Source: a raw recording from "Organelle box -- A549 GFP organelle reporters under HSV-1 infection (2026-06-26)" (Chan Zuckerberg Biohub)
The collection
Live human A549 lung adenocarcinoma cells, each well carrying one GFP-tagged organelle marker, are filmed uninfected or with mCherry-tagged herpes simplex virus 1 (HSV-1) at MOI 3, so that organelles can be compared with and without infection. For this marker there are 9 uninfected fields (well A6) and 32 infected fields (wells B6, C6).

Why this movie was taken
It is one uninfected control field from well A6; no virus was added. Top left: GFP-CLTA, marking clathrin-coated vesicles, as a maximum projection that may not span the cells' whole depth. Top right: label-free phase, one plane. Bottom left: the viral mCherry channel, one plane, which would fill infected cells. Bottom right: Hoechst (DNA), one plane. Spinning-disk confocal, 0.352 µm per pixel. There are 7 frames, at 0, 3, 6, 9, 12, 15 and 18 h after virus was added to the infected wells; cells can move, divide or detach unseen between them. Contrast is fixed, with gamma 0.7, and the brightest parts can saturate. Bleaching, drift and focus are not corrected. Fields of one well may overlap and are not independent replicates. The field was not chosen for what it shows.

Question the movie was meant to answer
Without virus, what do the cells, their GFP-CLTA signal and their nuclei look like over 18 h, and does anything change?

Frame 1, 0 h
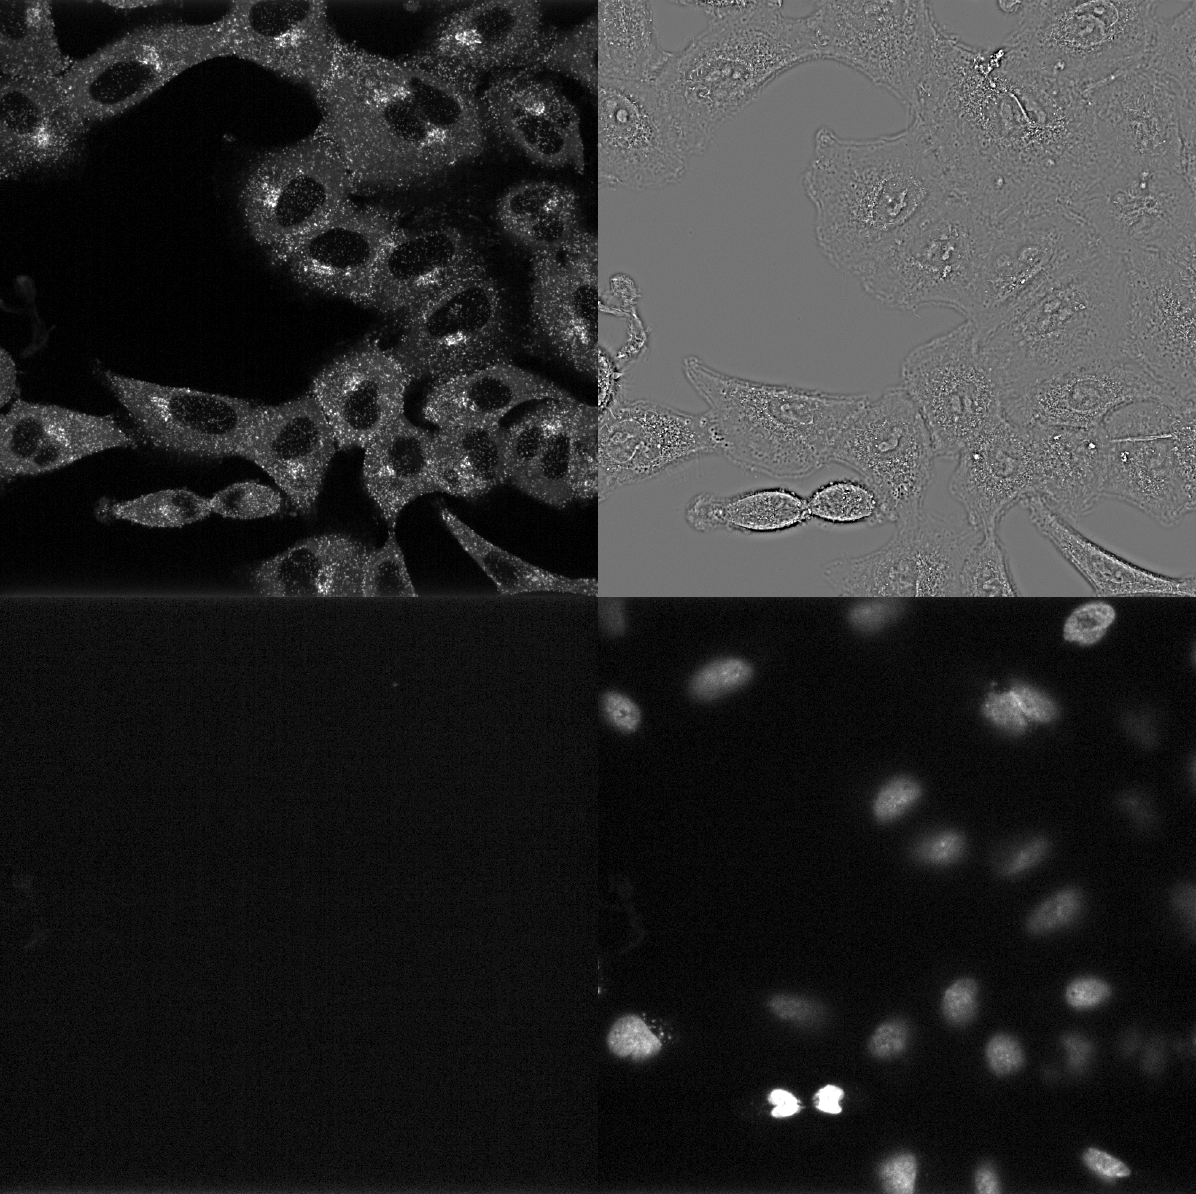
These A549 cells are running routine membrane traffic, with clathrin working at two main sites. Clathrin light chain A binds the heavy chains of the three-legged triskelia that assemble into coats, bending membrane into vesicles at the plasma membrane for endocytosis and at the trans-Golgi network and endosomes for sorting. GFP-CLTA shows both pools: fine puncta scattered across each cell, probably mostly plasma-membrane pits and small endosomal carriers, and a dense cluster beside the nucleus, where the trans-Golgi and recycling endosomes normally sit. The diffuse haze is probably unassembled clathrin in the cytosol. Nuclei exclude it, and the dots over them likely lie on membrane above or below, merged by the projection.

The cells form a spread, flat but incomplete epithelial sheet, with almost a third of the field still bare. Most nuclei are smooth interphase ovals, but one large cell holds two touching nuclei and a few others are lobed. Many fine Hoechst specks lie beside one nucleus on the left, too small and numerous for typical micronuclei. One pair is finishing division: two compact, bright chromatin masses lie in daughters still joined by a narrow bridge, one with a small clathrin patch already beside its chromatin, so the population is cycling. The mCherry channel is essentially empty, as expected without virus. The next 18 h will show how much growth, movement and ordinary clathrin variation occur without infection, the baseline for judging HSV-1 effects.

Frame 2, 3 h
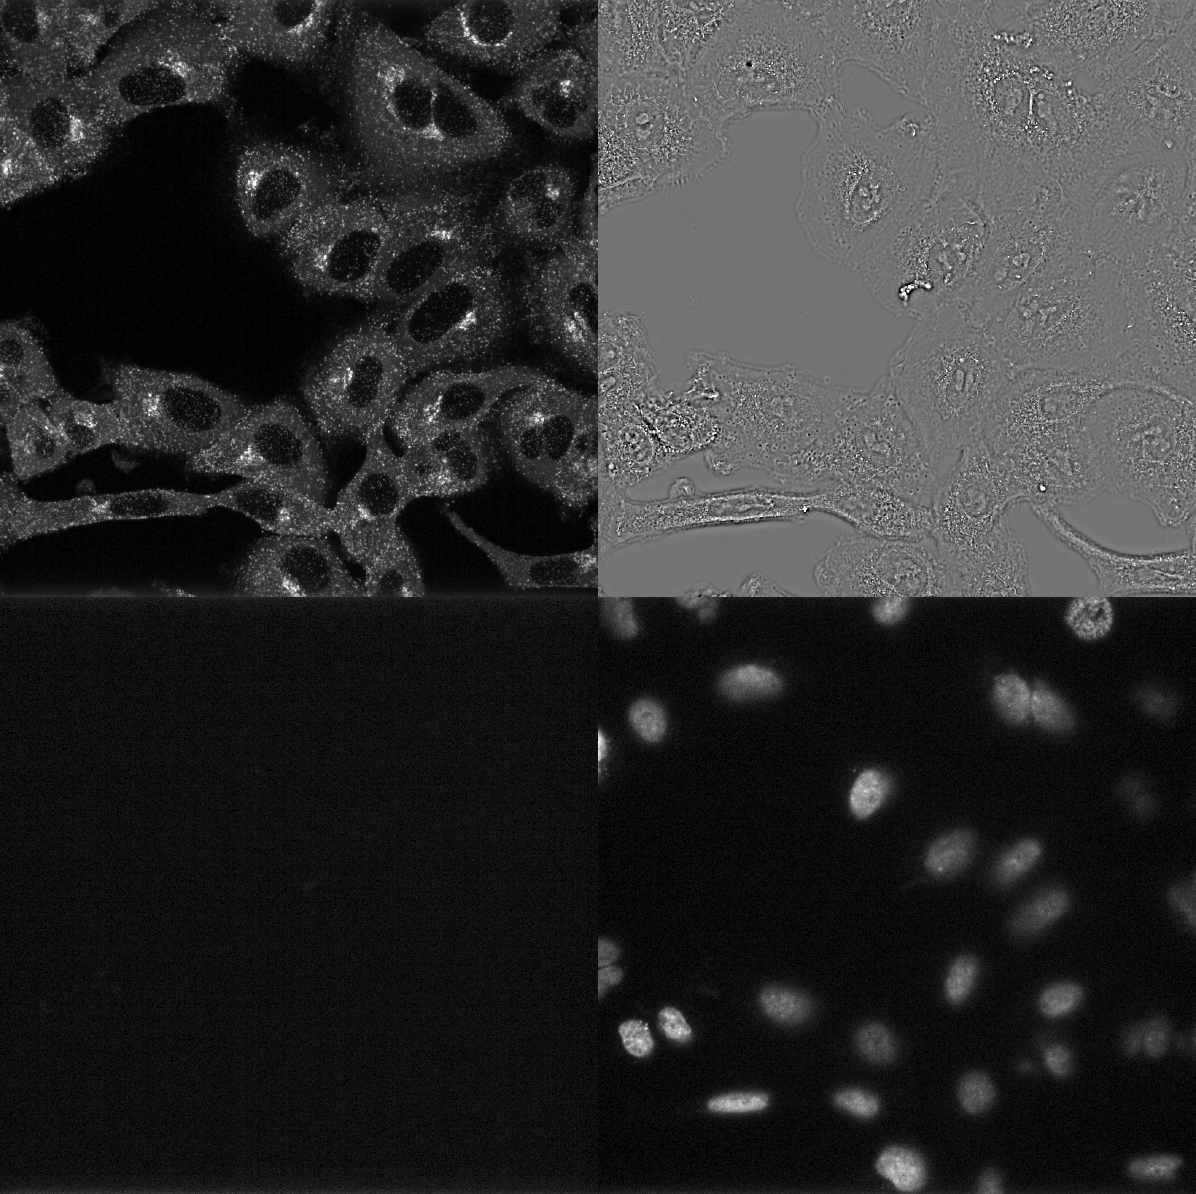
The dividing pair has left mitosis: its compact chromatin has relaxed into two interphase nuclei, and the daughters have flattened and lengthened, though they still touch at a narrow neck. Each now has a clathrin cluster beside its nucleus. This fits the Golgi and endosomes regrouping around the centrosome after division, as known from other cells, while spreading likely reflects renewed adhesion to the substrate.

At the left, the cell with DNA specks has given way to two small adjoining cells with similar, bright nuclei. It may have divided unseen, but migration could also explain this. Cells around the open space have shifted and spread, probably by actin-driven crawling.

The two clathrin pools persist without obvious gain or loss. In one central cell the perinuclear cluster has moved to the opposite side of the nucleus, so its position alone varies without virus. One nucleus at the upper right is coarsely textured, possibly early prophase. mCherry remains absent.

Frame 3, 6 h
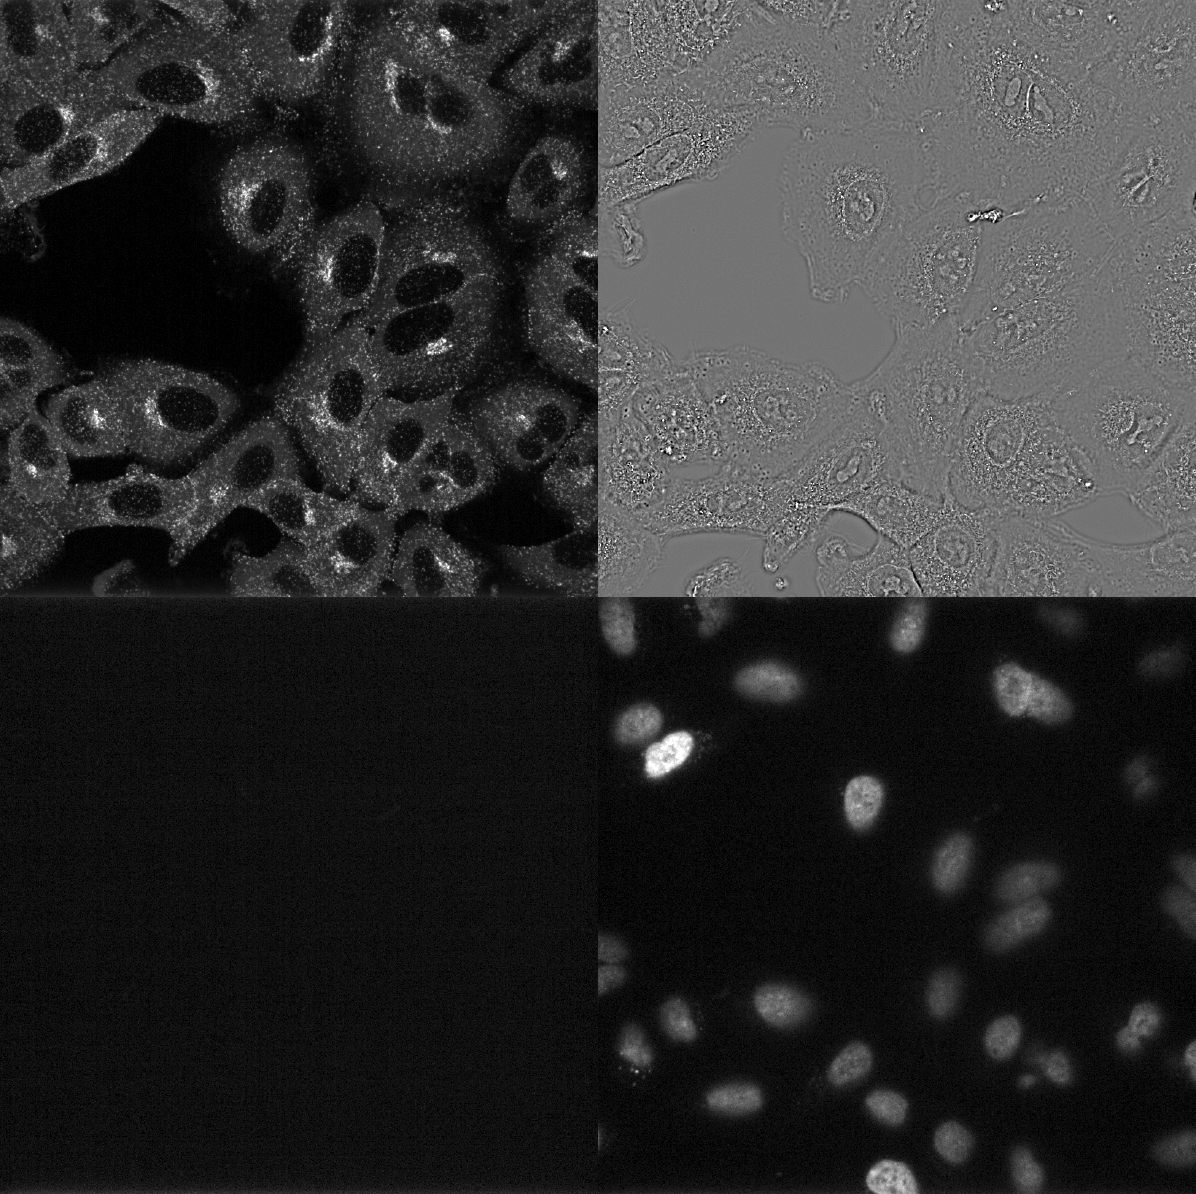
The two daughters of the earlier division have probably parted. The narrow neck between them is gone, and a neighbour, recognisable by its clathrin cluster, appears to have pushed a process between them. The left daughter has pulled in its long tail and spread, while its slender nucleus has broadened. Cell shape and nuclear shape change together here, probably because spreading relaxes cytoskeletal forces squeezing the nucleus.

Crawling and spreading have narrowed the small gaps lower in the sheet, and the large opening has also lost about a quarter of its area since 3 h. A cell with a bright, speck-associated nucleus now lines its upper left edge; this nucleus was only just entering the field at 3 h, so the cell migrated in.

Clathrin puncta and perinuclear clusters persist as these cells remodel, so both pools seem robust. In one cell the cluster sits among several separate nuclear lobes, already present at 0 h, showing that irregular nuclei occur without virus. The possible prophase nucleus is no longer recognisable; a smoother, dim nucleus lies nearby, so mitosis is unconfirmed. mCherry remains absent.

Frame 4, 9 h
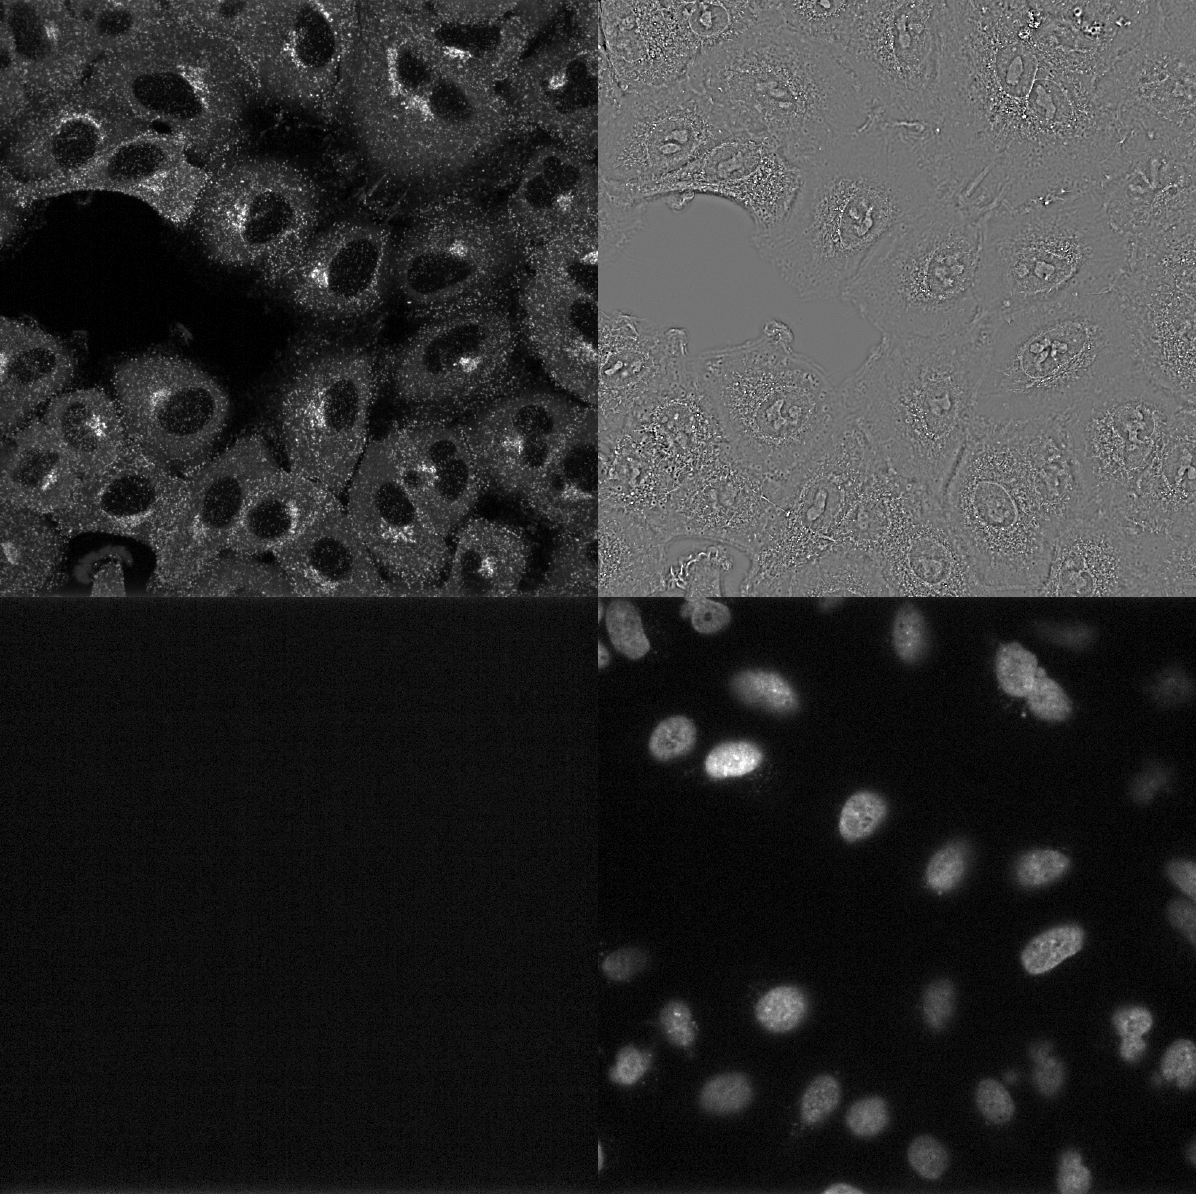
The sheet is closing its gaps by crawling. The cell with the bright, speck-associated nucleus and its neighbour have moved together along the upper edge of the large opening, where their shared margin now forms a smooth concave arc. Such arcs usually mark contractile actin under tension between adhesions, though actin is unlabelled here. The bare area of the opening has fallen by roughly another third, and the small lower gaps have largely filled, except one into which a cell extends a fan-shaped process.

Right of centre, two closely packed nuclei that at 6 h seemed to share one cell body now lie in distinct cells separated by a thin gap. Each cell has kept its clathrin cluster on the side away from the other. They are tightly apposed neighbours rather than daughters of a recent division: at 0 and 3 h they were already separate nuclei with their own clusters, so they came together and then moved apart.

The multilobed nucleus and the touching pair at the upper right persist, so these irregular nuclei are compatible with at least short-term survival. Both clathrin pools look unchanged despite the movement, and mCherry remains absent.

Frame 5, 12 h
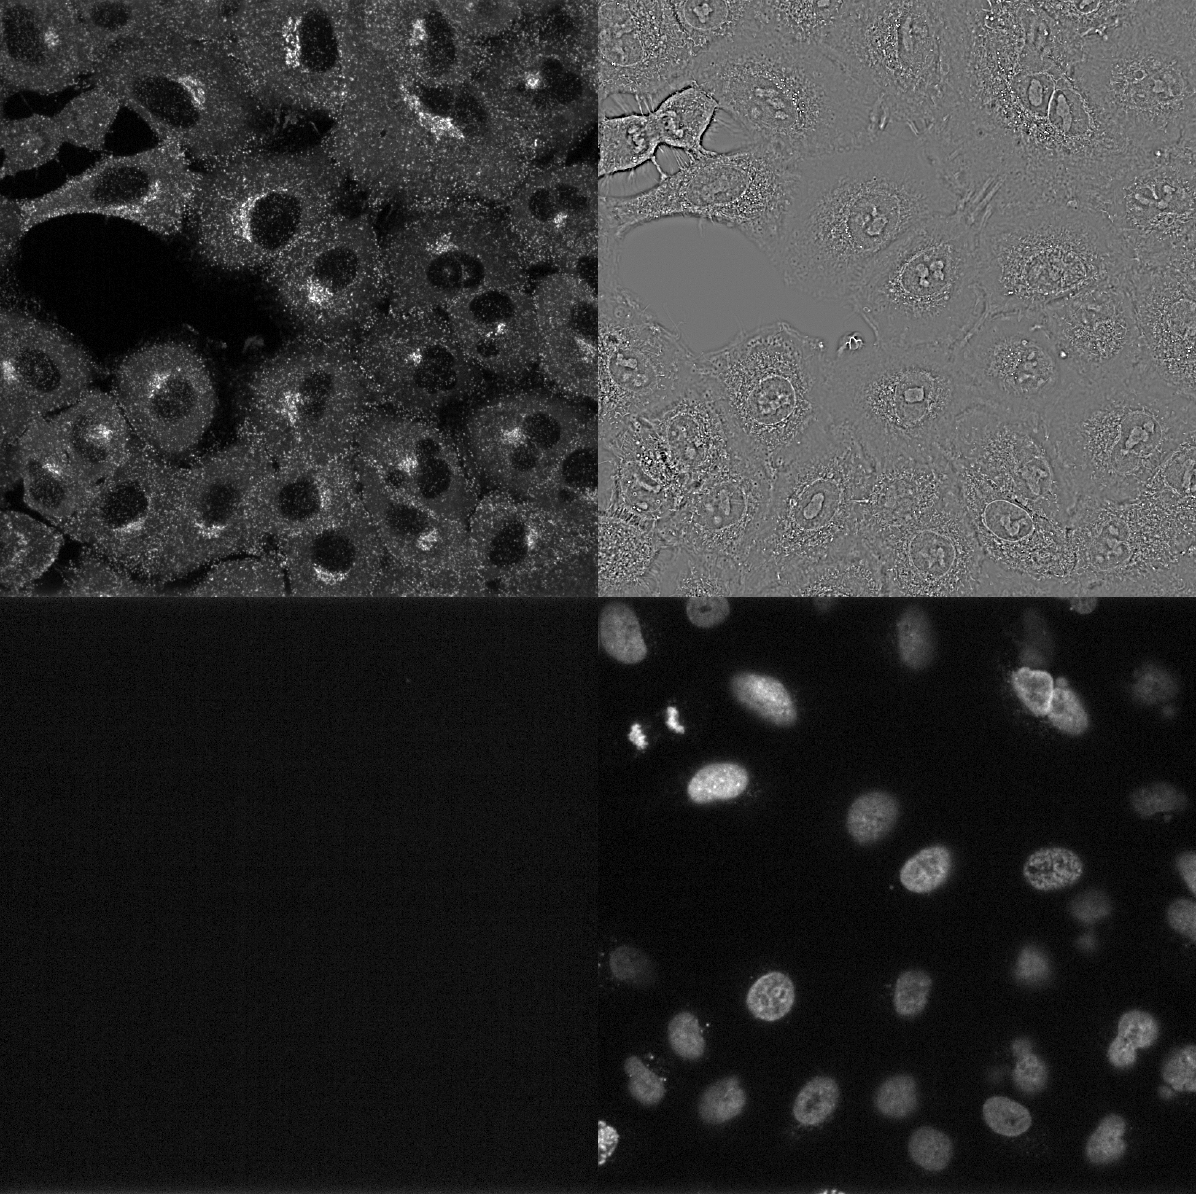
The sheet is still proliferating as it closes. The cell that shared the upper edge of the large opening with the bright-nucleus cell has probably divided: its interphase nucleus has given way to two compact chromatin masses in small daughters joined by a narrow bridge, a late-mitotic stage. The daughters remain contracted and tethered to the substrate by thin retraction fibres, leaving gaps that the spread mother had covered. Neither shows a clear perinuclear clathrin cluster, consistent with the Golgi and endosome dispersal known in mitosis. At the lower left margin, a nucleus cut by the field edge holds thick, condensed chromatin threads, so another cell is probably in prophase.

Right of centre, one elongated nucleus has been replaced by two smaller, dimmer ones in adjacent cells, each with a clathrin cluster. This was probably an unseen division and rapid regrouping; a small DNA body beside one nucleus may be a micronucleus. Just above, a nucleus has become coarsely textured with less distinct nucleoli, possibly early prophase.

The bright-nucleus cell now spans the concave edge alone. Fine Hoechst specks now flank several nuclei in otherwise healthy-looking cells. Elsewhere both clathrin pools persist, and no mCherry signal suggests infection.

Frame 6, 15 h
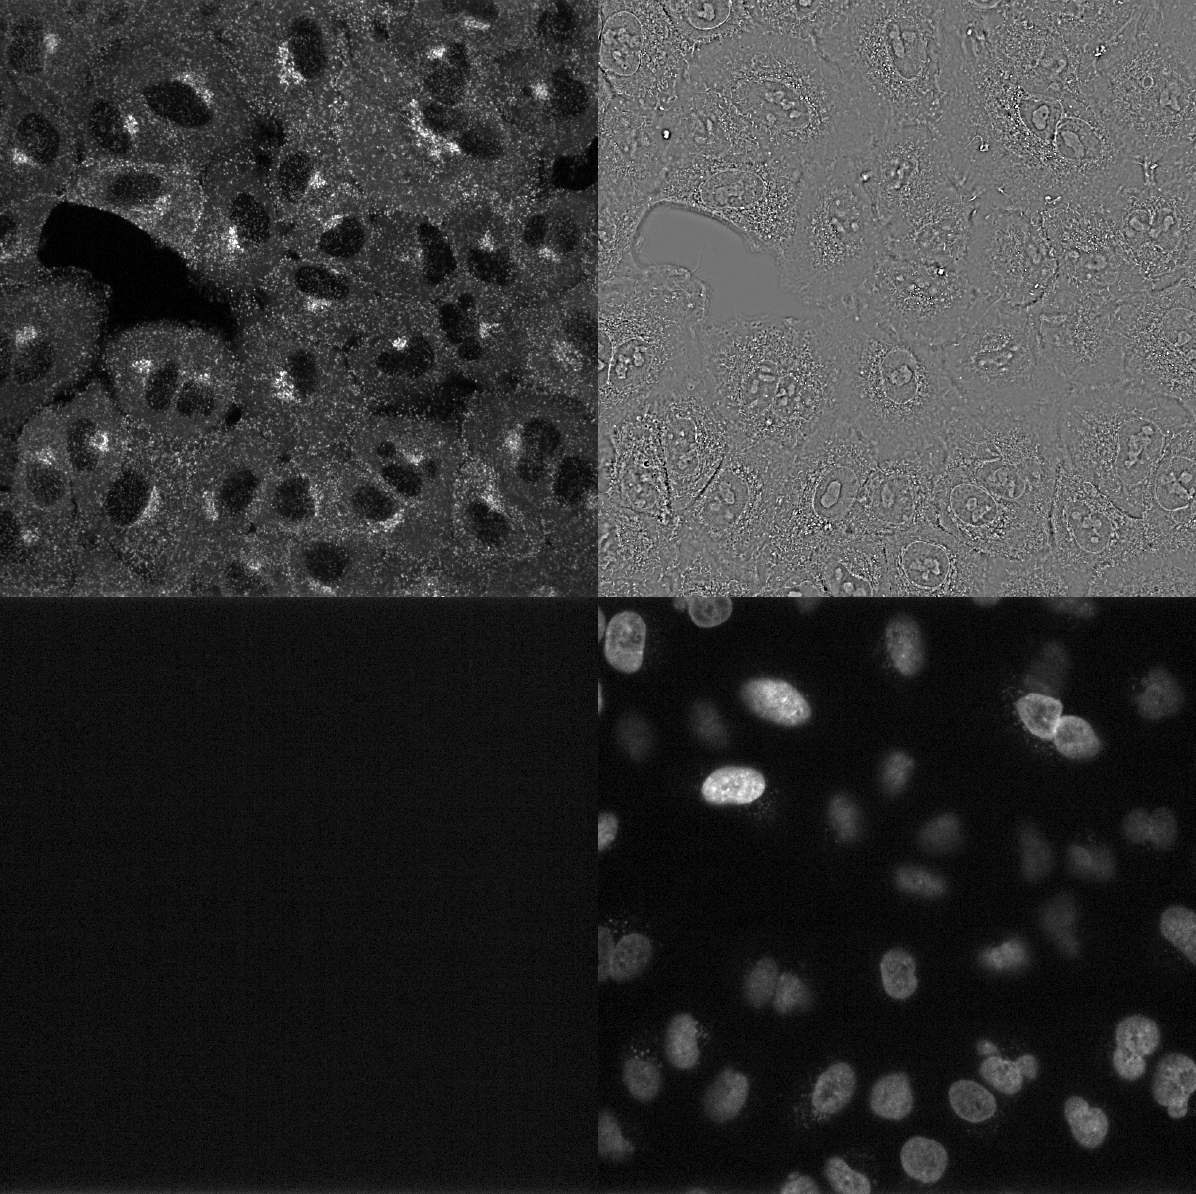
The sheet is filling in through a cluster of probable divisions. The 12 h late-mitotic pair has spread into two interphase daughters, each with a clathrin cluster again, so the cluster's absence at 12 h was temporary. The gaps around them have closed.

Right of the opening, two large nuclei have given way to four smaller, dimmer ones, each with its own cluster. The coarsely textured nucleus has likewise been replaced by two, supporting the prophase reading. No mitosis was caught here, but paired replacement makes unseen division likelier than migration. The new nuclei are blurred as well as dim, so they probably lie outside the single Hoechst plane and their dimness says little about DNA content.

The cell below the opening now holds two nuclei and two clusters with no clear boundary between them: daughters whose border is unresolved, or a binucleate cell after incomplete cytokinesis. Cells around the opening have advanced into it, roughly halving its bare area, while the bright-nucleus cell still lines its upper edge. Puncta persist throughout, and mCherry remains absent.

